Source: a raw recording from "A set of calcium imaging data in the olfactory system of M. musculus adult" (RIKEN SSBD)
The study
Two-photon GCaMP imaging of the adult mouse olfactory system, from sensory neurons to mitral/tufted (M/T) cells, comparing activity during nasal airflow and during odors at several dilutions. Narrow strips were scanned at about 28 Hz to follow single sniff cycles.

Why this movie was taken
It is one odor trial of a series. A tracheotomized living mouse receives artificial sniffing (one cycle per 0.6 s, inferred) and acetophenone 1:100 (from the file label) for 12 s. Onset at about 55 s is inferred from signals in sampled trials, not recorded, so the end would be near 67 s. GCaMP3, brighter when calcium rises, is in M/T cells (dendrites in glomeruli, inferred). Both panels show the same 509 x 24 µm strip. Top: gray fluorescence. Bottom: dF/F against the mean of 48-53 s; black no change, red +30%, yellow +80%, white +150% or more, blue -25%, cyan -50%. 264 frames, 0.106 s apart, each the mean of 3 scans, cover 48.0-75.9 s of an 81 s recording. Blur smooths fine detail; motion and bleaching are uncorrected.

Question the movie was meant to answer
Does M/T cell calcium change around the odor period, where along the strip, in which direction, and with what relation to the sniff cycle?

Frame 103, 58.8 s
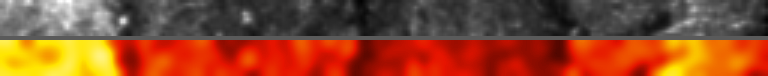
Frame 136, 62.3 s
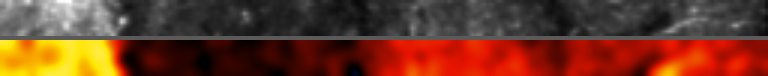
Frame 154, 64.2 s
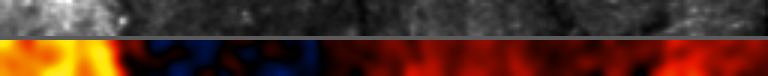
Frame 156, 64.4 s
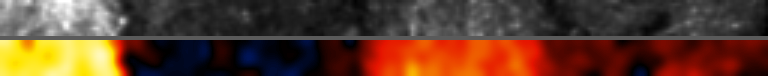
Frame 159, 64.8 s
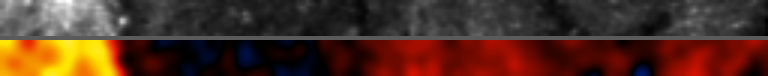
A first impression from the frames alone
Early-phase and late-phase territories lie interleaved within half a millimetre. Seen: the brighter end and the territory past the gap peak together. The stretch lying between them peaks about 0.3 s later, nearly opposite. The very end also tends to rise as the early pair falls (61.8, 64.0, 66.6 and 67.1 s). At 58.8 s the territory past the gap is in its trough while the very end is high; by 59.1 s the territory past the gap is high and the stretch has dropped. Even close to baseline, the stretch is slightly positive when its neighbors are low (62.3, 63.1 s) and slightly negative when they are high (63.9, 64.4 s). Inference: neighboring glomeruli may divide the sniff cycle, through receptor latency or through inhibition from the early group onto the late group. Motion or scattered light would tend to give in-phase changes.

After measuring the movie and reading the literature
Neighboring odor-map patches peak half a sniff apart
In one strip of one mouse's olfactory bulb, during one odor, two patches brighten together and the patch between them about 0.29 s later in each 0.6 s sniff, in all four trials examined; why is untested.

Each glomerulus of the olfactory bulb gathers axons of one receptor type, and mitral and tufted cell dendrites carry its output. This strip crosses five territories, probably single glomeruli or small groups (inferred), while a mouse on artificial sniffing receives acetophenone. All that follows is one field of view, one odor, four trials. The tests that would reveal the cause (sensory terminals, airflow trace, changed sniff period, silencing) could not be run.

What is seen: the bright end (A) and the territory past the gap (C) cycle together, within 60 ms in 36 of 36 windows. The stretch between them (B) lags A by 278-300 ms in 4 of 4 trials, half of the 600 ms sniff, and by 200-400 ms in 33 of 36 windows. The far end (E) is late in 27 of 36 windows. D fits neither group: its phase is intermediate and variable. So early, late, early holds for A, B and C; a clean two-group alternation along the whole strip does not. Late in the odor B is faint, uneven from left to right, and lost in one trial.

It is not explained by in-plane movement (about 0.02 um) or by light or electronic crosstalk from A, since A keeps cycling after odor and B does not oppose it. Averaging three scans per frame and dividing by a fixed baseline affect all territories alike and cannot produce opposite phases.

The cause is untested. Input latency explains part: the territories start in a fixed order, A, C, B, D, E, over 0.3 s in all four trials. But B starts only 0.13 s late and settles at 0.29 s, so rise time, adaptation or inhibition must add to it. Inhibition from early glomeruli is possible and has precedent, but nothing here shows it.

The phases are not simply fixed by airflow either. In plain air A, B and C already cycle weakly (2-4%), with C leading A by 91-181 ms in 8 of 8 half-baselines. With odor they coincide, while B moves from slightly ahead of C to half a cycle away. D and E show no significant airflow rhythm.

Different timing of glomeruli to one odor is known; the nearest paper I opened is PMC8059884. The probable source, Iwata et al. 2017, whose title concerns phase coding, could not be read. What remains without an open precedent is only this particular alternation of three neighbors, an ordinary instance of a known principle.

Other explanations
1. Odor-driven inhibition of late glomeruli by early ones as the necessary cause: about 20%; as a contributor, quite possible. For: B's offset exceeds its start delay; the B-versus-C half-cycle relation appears only with odor; a preprint shows early glomeruli suppressing output of late ones. Against: B, D and E are already late in the first sniff. After odor A still cycles at about 0.21 while B shows only 0.004, near in phase with A, so A alone does not impose it. C returns then to resting modulation (0.025), so C-driven inhibition is not excluded.

2. Motion: under 2%. Sniff-locked displacement is at most 0.11 enlarged pixels, about 0.02 um; after registration B lags 282-296 ms at 1-6 s. Focus shifts were not measured directly.

3. Detector undershoot or scattered light from A: under 1% as the cause. It predicts antiphase in B after odor, which is absent; scatter would be in phase. The tiny near-in-phase B signal after odor, and the shorter lag of B's right third late in odor, may include a little stray light from A or C.

4. Blood flow or another systemic signal: under 3%; it does not predict the borders or the phase change with odor.

5. Different cell classes or depths in different territories: about 10-15%, untestable here.

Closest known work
Nearest opened: PMC8059884 (passages read). Glutamate input to mitral/tufted dendrites: glomeruli activated by the same odor have different onset latencies and durations (10th-90th percentile onsets about 0.19-0.45 s), close to sensory terminals. Same: glomerulus-specific timing to one odor. Differs: glutamate sensor, 0.25 Hz inhalation; no antiphase neighbors in the passages read. Left as new: only the antiphase alternation at 1.66 Hz in this strip, and its difference from the air phases.

PMC6597857 (passages read): mitral/tufted calcium with artificial inhalation; latency diversity beyond sensory input, feedforward inhibition proposed. Slow inhalation, mostly single cells.

PMC12236928 (preprint, passages read): cells of late-activated glomeruli are suppressed. Supports the inhibition rival; no sustained alternation in the passages read.

PMC7378796 (passages read): sniff phase of sensory terminals, mitral and tufted cells; odor phase advance in mitral cells.

PMC13116878 (read around a passage): cites Iwata for airflow responses in about 50% of glomeruli at axons, 80% at mitral dendrites.

PMC3610170 (passages read): wide-field mitral/tufted imaging; no antiphase found in the passages read.

PMC10957668 (passage read): review citing different respiratory phases of mitral and tufted cells.

Iwata 2017: probable source, not opened.

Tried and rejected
Motion in the image plane: rejected. Detector or scatter crosstalk, post-odor control: rejected as the cause. Saturation and repeated frames: negligible. Noise, against neighboring frequencies: rejected for A, B, C, D and E in odor; not rejected for D and E in air. Detrending choice: does not matter for B, C or E; moves D (74-170 ms). Start delay as the whole cause of B's lag: rejected (0.13 against 0.29 s).

Data handling: each frame is the mean of 3 scans at 0.106 s, about 5.7 frames per cycle. This treats all territories alike and cannot create a relative phase (reasoning, not tested on raw data). Dividing by a fixed baseline changes amplitude, not phase. Blur of about 4 um mixes only the borders. The offset left in affects amplitudes only. One plane of a narrow strip may merge glomeruli, which bears on what a territory is.

Withdrawn from my first version: 'phase flat inside B' for late odor, C 'silent' after odor, and B 'nearly opposite A' in air. The steepest-rise measure was unstable for C and E and not used. Searches 12, 17, 22 and 25 found no open paper with this exact case.

